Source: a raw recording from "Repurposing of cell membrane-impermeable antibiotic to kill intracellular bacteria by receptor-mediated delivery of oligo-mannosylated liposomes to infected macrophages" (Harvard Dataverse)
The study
The authors inject gentamicin-containing liposomes, with or without oligomeric mannose on their surface, into the hindbrain ventricle of zebrafish larvae at about 48 h post-fertilisation, and film liposomes and macrophages.

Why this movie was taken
It is one of seven recordings (three control, four mannosylated), made to compare the formulations; this is fish 5, mannosylated. No infection is described. The larva, Tg(mpeg1:Gal4-FF);Tg(UAS-E1b:nfsB.mCherry), is held in agarose with tricaine and PTU; head and yolk region are in view. Magenta: macrophages (mCherry). Green: DiD (liposomes). Both have background haze, and the ventricle's DiD glow probably bleeds into magenta, so white alone does not prove uptake. Stereomicroscope, 2.58 µm per pixel, 144 frames, 10 min apart, 0 to 23 h 50 min; the first frame is 1 h 20 min (archive) or 120 min (paper) after injection. Each frame is one automatically chosen best-focus plane of 10 over 486 µm, so cells can blur, appear or vanish through focus alone. Fixed contrast, no bleaching correction. Inferred artefacts: black alignment borders, a slight shift at 5 h 20 min, blur from about 18 h, a jump and refocus at about 22 h 40 min.

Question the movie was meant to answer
How do the liposome signal and the macrophages behave over time after injection, and do they come to coincide?

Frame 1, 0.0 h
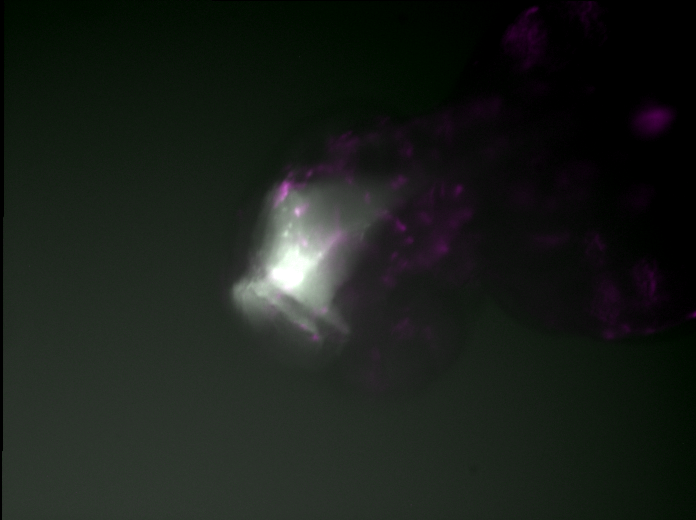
The hindbrain ventricle of this two-day-old larva is a fluid-filled brain cavity under a thin roof, continuous with the ventricles further forward. In other zebrafish work, it normally holds few macrophages but recruits them when microbes or particles are injected. At this age, macrophages come mostly from an early wave that arises near the yolk and patrols head tissue; some enter the brain and become microglia. They engulf particles, and mannose on the liposomes could favour capture through lectin receptors such as the mannose receptor. The experiment tests whether macrophages gather at this depot and acquire its DiD.

An hour or two after injection, most of the liposome label is still confined to the brain cavities: DiD is intense in one pool, fades along a cavity tapering toward the trunk, and continues into narrow strips at the front, probably anterior ventricles or a lateral recess seen edge-on. The head seems to lie obliquely, so the edge I call dorsal or outer is the side away from the nearer eye, and the deeper margin is the side toward it. mCherry-positive macrophages are spread through the head behind the eye and over the yolk, with a dense cluster on the dorsal edge and a few cells over the cavity. That cluster could be early recruitment, perhaps to the injection wound, or resident cells. The clearest small DiD punctum shows no mCherry beyond the bleed-through seen in the haze, so it fits a liposome clump better than a laden macrophage.

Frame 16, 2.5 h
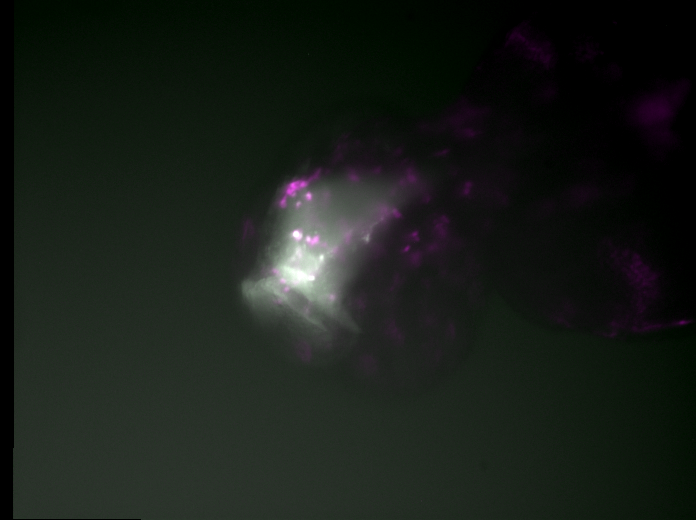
Macrophages are probably collecting at the liposome depot, and some may have begun to take up its label. The dorsal-edge cluster persists and now includes several compact, rounded cells, while another small group appears over the middle of the cavity from about 1.3 to 1.7 h and is still there at 2.5 h. At ten-minute sampling I cannot trace these cells' routes, so entry from the cluster or surrounding tissue is a guess, and sharper focus may reveal cells already present.

One or two bodies in the middle group carry compact, strong DiD, standing out from the ventricular haze. The most intense is clipped at its core and exceeds bleed-through in mCherry only slightly, mainly around its rim, so it may be a macrophage filling with liposomes or one touching a clump. From about 1.7 h a DiD spot on the deeper margin shows no mCherry beyond bleed-through and barely moves, as a lodged clump or unlabelled lining cell would. The intense pool loses its broad core, mostly between 0.8 and 1.7 h, leaving a narrow band; it briefly recovers at about 1.5 h, so focus contributes alongside spreading, settling or bleaching, and this does not measure uptake. Much diffuse label remains in the cavities.

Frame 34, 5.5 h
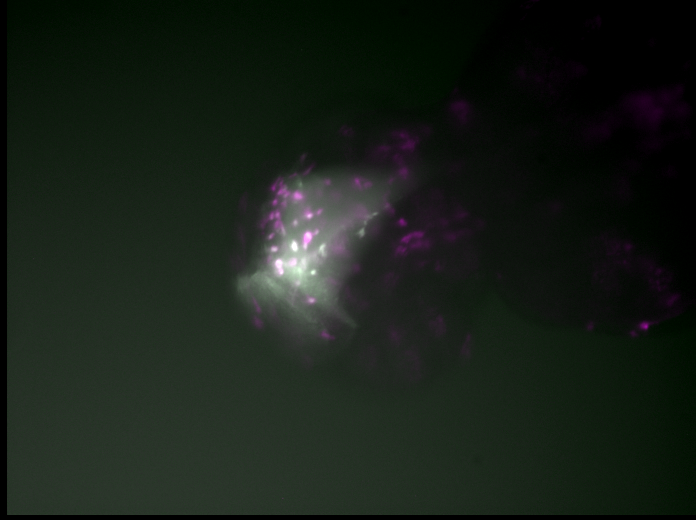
Macrophages are now spreading from the dorsal-edge cluster across the liposome-filled cavity. The cluster stays compact until about 3.5 h, loosens by 4.0 h into many separate cells along the cavity's outer side, and by 5.0 to 5.5 h mCherry-positive cells reach the intense DiD pool. Because this builds over several frames, focus alone is an unlikely cause, although individual routes remain untraceable and cells may lie on the roof rather than in the fluid. Attractants from the wound or from macrophages that have already fed could drive it.

Compact DiD spots also multiply among these cells, several overlapping mCherry, which strengthens the case for uptake. Others carry little mCherry and could be free clumps or label in other cells, as could the nearly stationary spots on the cavity's deeper margin. The pool's bright band persists to 5.0 h and has broken into spots by 5.5 h; uptake may contribute, but the shift at 5 h 20 min and refocusing confound that timing. Diffuse DiD remains, so clearance is incomplete.

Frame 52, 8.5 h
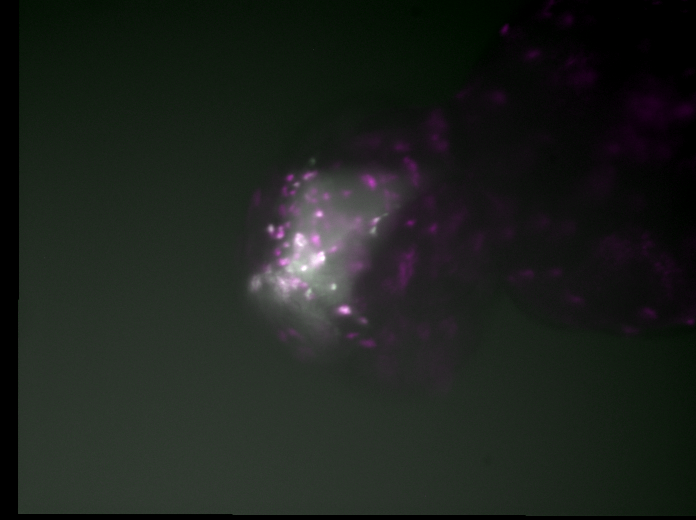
Macrophages now appear to be concentrating liposome label into cell-sized packages, and some label-bearing cells travel away from the main depot. Between 6.0 and 8.0 h, compact DiD bodies enlarge within the intense pool with mCherry around them, probably laden macrophages clumping on the same material. Their cores are clipped and show no mCherry beyond bleed-through, so they could also be liposome clumps with macrophages against them. They look looser and less intense by 8.5 h, which may be dispersal or refocusing.

Better evidence for uptake comes from outside the haze, where bleed-through matters less. From about 7.5 h a strongly DiD-loaded cell with weaker mCherry moves some 60 µm along the cavity's outer side within an hour. Another, clearly rich in both labels, shifts about 75 µm outward from the pool to the front-deep margin by 8.3 h: these probably are macrophages crawling with their load. More mCherry-positive cells also reach the labelled anterior strips from about 7.5 h, while the dorsal-edge cluster thins, consistent with redistribution. The strips' diffuse DiD weakens, through uptake, spreading or bleaching. The deeper-margin spots still barely move and the nearer lacks mCherry, but from about 8.0 h an mCherry-positive cell lies against them, perhaps a macrophage finding a stuck clump.

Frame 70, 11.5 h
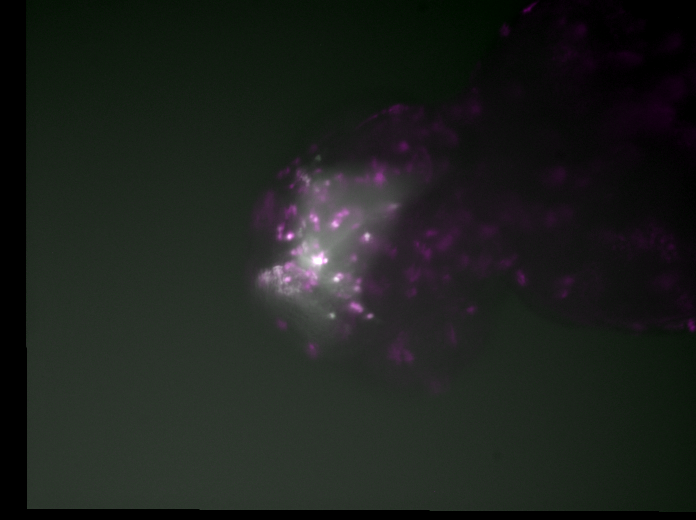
Macrophages seem to keep packing the liposome label into compact bodies, now mainly turning over material at the depot rather than gathering there as a new wave. Several separate double-positive bodies in the intense pool at 8.5 to 9.5 h draw close together by about 10.5 h, and one very intense DiD body with adjoining mCherry dominates at 11.5 h. Laden macrophages clustering or sharing debris would explain this, though overlap in depth could mimic it.

At the deeper margin, the long-stationary DiD spots, with an mCherry-positive cell already against them, give way at 9.2 h to one rounder, brighter body that contains mCherry, and from about 10 h it drifts toward the pool. A macrophage picking up a stuck clump is now the best reading.

Not every carrier is mCherry-positive: a compact DiD body with no mCherry beyond bleed-through leaves the pool and covers about 100 µm to the front margin between 8.7 and 9.5 h. Travel at roughly 2 µm per minute fits a crawling cell better than a lodged clump, perhaps a neutrophil or a macrophage with a silent reporter.

In the anterior strips, the label looks granular and mesh-like from about 10 h, with the same texture in mCherry, so it may be laden macrophages seen through scattering tissue. Hindbrain haze persists, so clearance remains incomplete.

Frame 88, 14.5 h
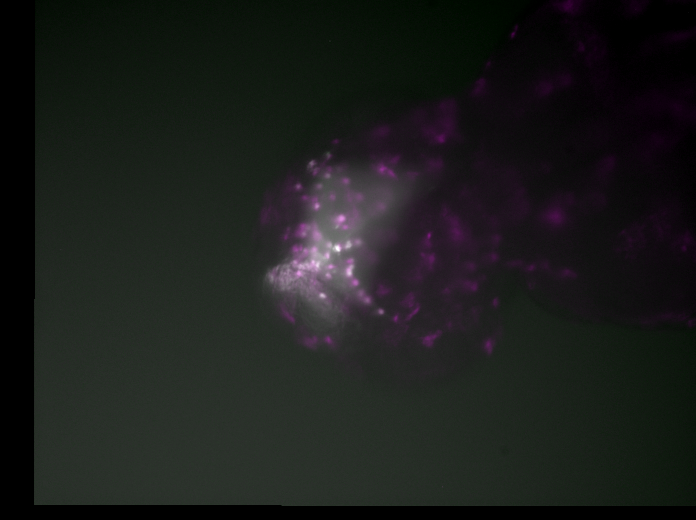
Label-bearing macrophages are now redistributing the liposome label: the crowded depot breaks up into many separate cells. The very intense DiD body persists to about 12 h, splits into several mCherry-overlapping bodies by 12.5 to 13 h, and by 14.5 h a looser scatter of smaller ones remains. Laden macrophages dispersing after feeding would explain this, though refocusing may exaggerate it. From about 13 h, rounded, mostly double-positive cells are also spaced across the hindbrain cavity.

The deeper-margin body moves about 60 µm toward the pool, mainly before 13 h, after allowing for head drift, which strengthens the case for a motile macrophage. The mCherry-low body at the front margin also works its way back toward the pool, by about 60 µm over these three hours, still without mCherry beyond bleed-through; that again favours an unlabelled phagocyte over a lodged clump. By 14.5 h double-positive spots line the cavity's front-deep edge, but the outermost is nearly stationary, so export is unproven.

The anterior mesh spreads and stays strong in both labels, consistent with laden macrophages collecting beneath scattering tissue there. Diffuse hindbrain label persists.

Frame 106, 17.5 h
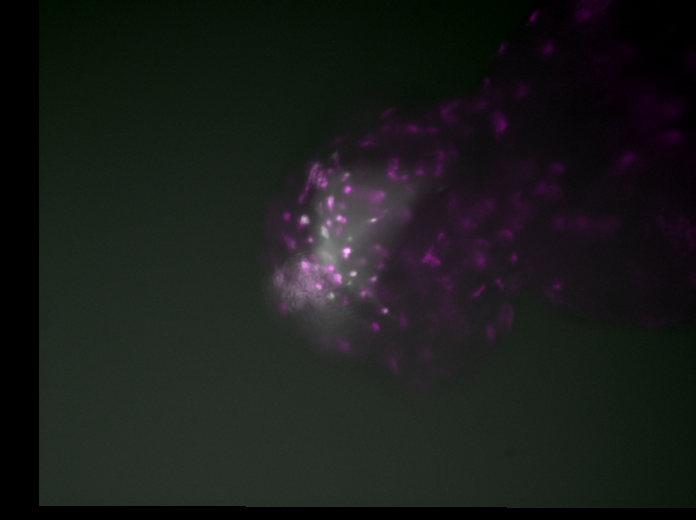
Macrophages continue to divide the liposome label into many separate cell-sized loads, now spread along the hindbrain cavity and its outer margin. A compact double-positive clump re-forms near the depot by 15.5 h, loosens by 16 h and has separated into discrete bodies by 17.5 h, so crowding there seems transient and repeated. A strongly DiD-loaded body near the outer margin from about 16 h lies outside the haze by 17 to 17.5 h, supporting true uptake. A smaller one probably shifts toward the trunk between 16.5 and 17.5 h, suggesting a motile laden cell.

At the dorsal edge, a tight mCherry group with little DiD persists from 15 h and looks stretched by 17.5 h; regathering or refocusing could explain it. Macrophages behind the eye and over the yolk show no obvious DiD, and the outermost front-deep spot scarcely moves, so distant export remains unsupported. The anterior mesh weakens, through uptake, bleaching or focus, while hindbrain haze persists.

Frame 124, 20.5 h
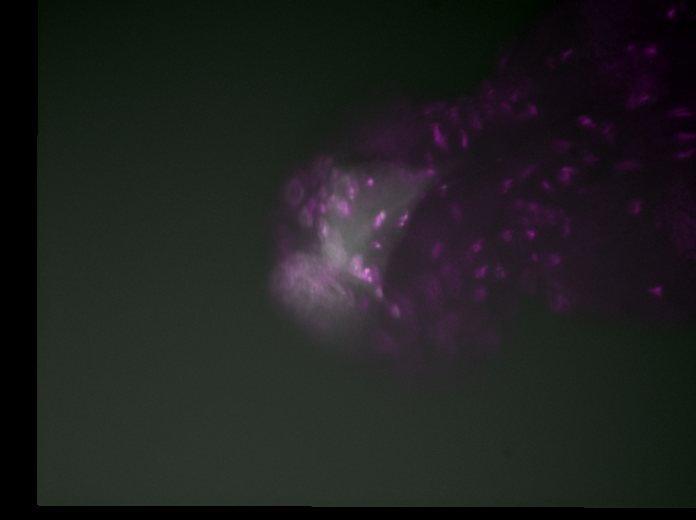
The macrophages keep most of the visible liposome label in and around the hindbrain cavity, with laden cells now clearest along its front and deeper margins. Several double-positive bodies draw together at the front-deep edge by 18.5 h, one is especially intense at 19 to 19.5 h, and a tight group remains at 20.5 h. From about 19 h, double-positive cells also appear along the deeper margin and change position between frames, which fits motile, laden macrophages surveying the cavity wall, though I cannot follow each one.

The apparent loss of cells from the outer margin is not evidence of departure or death: they swell into soft rings as focus leaves them, which also smooths the anterior mesh. Macrophages around the yolk and toward the trunk become sharper yet show no obvious DiD, so export remains unsupported. The outermost front-deep spot still barely moves and seems joined to the cavity by a thin strand, perhaps a tissue boundary or process holding it there. Diffuse hindbrain label persists, so uptake is still incomplete, or freed dye has entered tissue.

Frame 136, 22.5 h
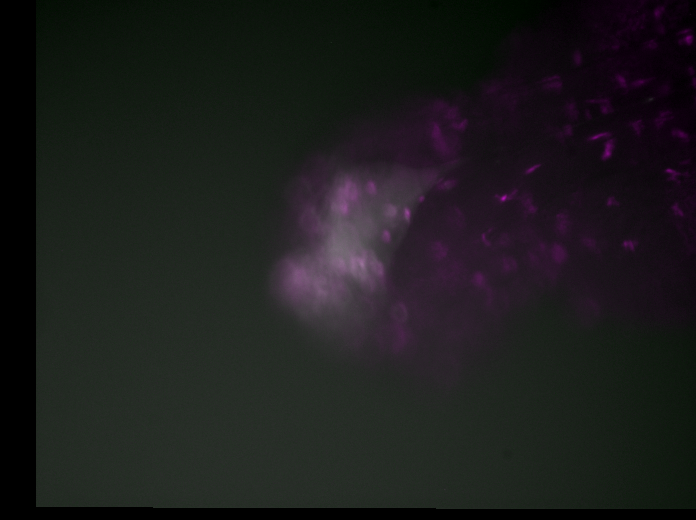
Laden macrophages are still rearranging along the walls of the hindbrain cavity, and the label shows no sign of moving out with them. At the front-deep edge, two intense mCherry-positive bodies with DiD at 20.8 h come together as one at 21.0 h, loosen at 21.2 h, stretch out by 21.5 h and appear as one compact rounded body at 21.8 h, probably cells crowding around shared material rather than fusing. Its apparent break-up by 22.5 h coincides with worsening blur, so dispersal is unproven.

On the deeper margin, a double-positive pair stays almost in place while its neighbours shift only slightly, so at least some laden cells are settled, which tempers my picture of motile surveillance there. Just beyond that wall, a tiny, stationary DiD spot with little mCherry suggests lodged liposomes or another cell type.

Toward the trunk, unlabelled-looking macrophages are slender and change shape and position, consistent with patrolling. Diffuse hindbrain DiD remains.

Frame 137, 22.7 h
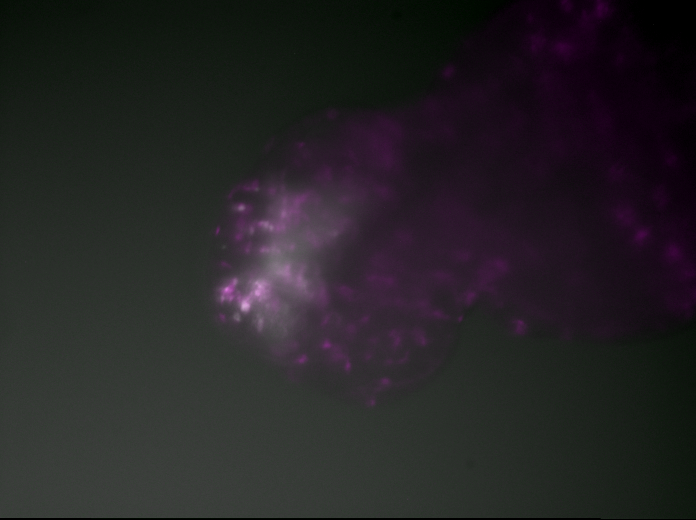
The laden macrophages have probably not rearranged much in these ten minutes: the larva shifted and focus moved, so a population hidden for hours is back in view. A blurred, mCherry-rich mass at the outer margin of the hindbrain cavity now resolves into a tight cluster of cell-sized bodies with intense DiD and mCherry, with smaller cells spaced along the same margin. This supports the view that the outer cells had persisted rather than left or died, and it means the apparent prominence of front and deeper-margin cells from 20.5 h was largely a focus bias.

Loads look uneven. Some mCherry-positive cells at the head's edge carry little DiD, while neighbours are strongly double-positive, perhaps because those nearest the depot fed most; a few DiD spots have little mCherry and may be clumps or other cells. Macrophages elsewhere in the head still show no obvious label, so export remains unsupported. Diffuse hindbrain DiD persists.

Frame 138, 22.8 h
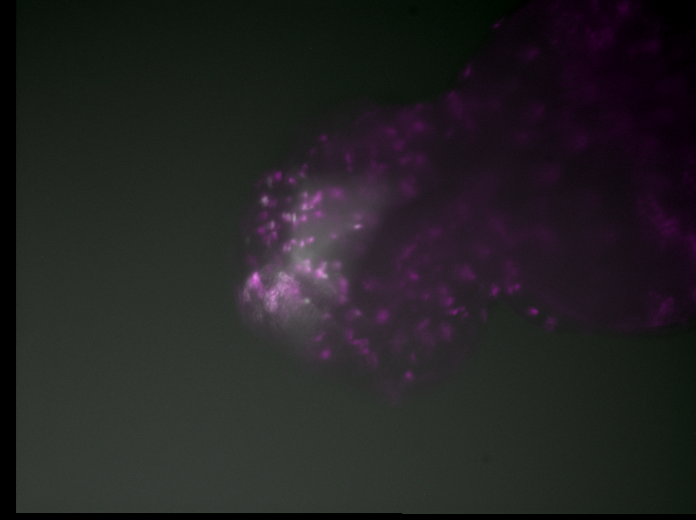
Most laden macrophages that can be compared have held their places over these ten minutes: once the head's shift is allowed for, cells along the outer margin and the double-positive cell isolated in the haze toward the trunk keep their spacing to within about a cell's width. The front and deeper side was blurred at 22.7 h, so steadiness there cannot be judged; in focus now, it shows strong double-positive bodies in a row. Nearby, a compact DiD spot with no mCherry beyond bleed-through lies where one sat for hours before the jump, so whatever holds that label has settled.

The tight outer cluster turns into a fine mesh, but its brightest patches lie close to where its cells were, so the cells are probably still there, out of focus. Both channels share this texture, which suggests light from laden macrophages scattered by overlying tissue.

Refocusing reveals many separate macrophages near the cavity with unequal DiD loads. Most macrophages elsewhere show no obvious DiD, leaving export unsupported, and diffuse label persists.

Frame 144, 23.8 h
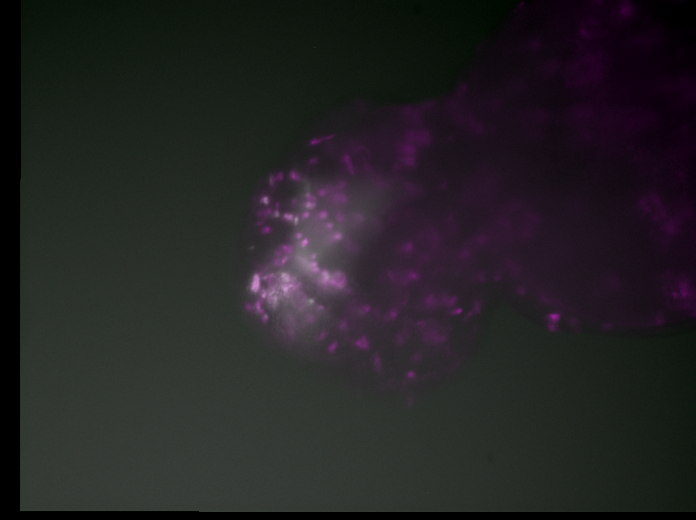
Laden macrophages are still repositioning within the hindbrain cavity nearly a day on. The double-positive cell isolated in the haze stays put until 23.0 h, probably shifts away from the trunk by 23.2 h, then nearly stops; nearby stationary DiD spots rule out head drift. Such stop-and-go motion fits a crawling macrophage carrying its load. Between the haze and the outer mesh, loaded cells line up along a dark tissue boundary by 23.7 h, then blur into a band at 23.8 h through focus.

As that focus changes, separate double-positive bodies reappear at the outer margin, supporting survival of the hidden cluster. Other laden cells hold position around an unlabelled rounded region, perhaps tissue they border. A slender mCherry-positive cell at the head's edge shows no obvious DiD.

Over the movie, macrophages and much of the compact DiD come to coincide, strongly suggesting uptake. Persistent haze and low-mCherry spots mean it is incomplete, export remains unsupported, and this fish alone cannot show that mannose is responsible.

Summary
Liposomes injected into the hindbrain ventricle form a particle depot that macrophages can enter and clear by engulfment. At 0 h, most DiD fills the brain cavities as a diffuse pool, with an mCherry-positive macrophage cluster on one edge. From about 4 to 5.5 h, macrophages spread across the cavity and reach the depot as compact DiD spots multiply. By 8.5 h, cell-sized double-positive bodies sit in the pool and just outside the haze, where bleed-through matters less; one has crawled about 75 µm out of the pool. At 9.2 h, a DiD spot stationary for hours becomes a brighter body with mCherry, which later moves off, as if a macrophage had collected it. Around the depot, laden bodies crowd together (10.5 to 12 h), separate (12.5 to 14.5 h), then crowd and separate again (15.5 to 17.5 h). By 17.5 h, many separate loads lie along the cavity and its margin. Blur limits the later reading, but refocusing after 22.7 h shows laden cells still present, and one probably crawls about 40 µm at 23.0 to 23.2 h. DiD over the depot roughly halves by 14 h while the haze toward the trunk hardly changes, so bleaching alone does not explain the loss; uptake, spreading and focus remain. Export to distant tissue is not supported: macrophages toward the yolk and trunk stay free of measurable DiD.

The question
The movie answers this partly. The liposome signal changes from a mostly diffuse pool at 0 h to many compact spots by 8.5 and 17.5 h, while macrophages become more numerous in and around the depot. Much of the compact DiD comes to coincide with mCherry beyond what bleed-through gives. The best evidence is the moving double-positive cells outside the haze at 8.5 h, the 9.2 h pick-up, and the loaded cell at 17 to 17.5 h; 23.8 h shows that coincidence lasts. Uptake is therefore likely, but adhesion or overlap in depth cannot be excluded, and the most intense early bodies are clipped, so their mCherry is uncertain. Coincidence is incomplete: haze and mCherry-low spots remain. Focus changes prevent reliable counts or rates. One fish cannot test mannose's effect, and a control larva from the same set shows a similar sequence of gathering, crowding and double-positive bodies.

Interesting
Laden macrophages repeatedly crowd and separate near the depot (10.5 to 17.5 h). They may signal to one another or share large clumps; in other zebrafish work, phagocytes cluster around live fungal spores in this ventricle but much less around killed ones [PMC4631785], so clustering around sterile liposomes would be notable. I am moderately sure of the crowding, less of its cause. Confocal tracking with sparsely labelled macrophages, with and without blocking chemoattractant signalling, would test this.

One compact DiD body without detectable mCherry travels about 100 µm between 8.7 and 9.5 h, works partly back, and then a similar one stays almost fixed to the end. It could be a neutrophil, since neutrophils also enter this ventricle when microbes are injected [PMC4631785], or a macrophage with a silent reporter. Other mCherry-low spots, such as the one beyond the deeper wall, never move and could be lodged clumps or lining cells. I am fairly sure of the movement, unsure of identity. Imaging DiD with neutrophil and endothelial reporters, plus macrophage antibody staining, would identify them.

Macrophages near the depot carry unequal loads, while those elsewhere show no DiD. This could mean that access limits feeding, or that subsets differ in receptors. I am moderately sure, since focus alters brightness. Photoconverting cells by position and measuring DiD per cell in full stacks, with receptor blockade, would separate these.

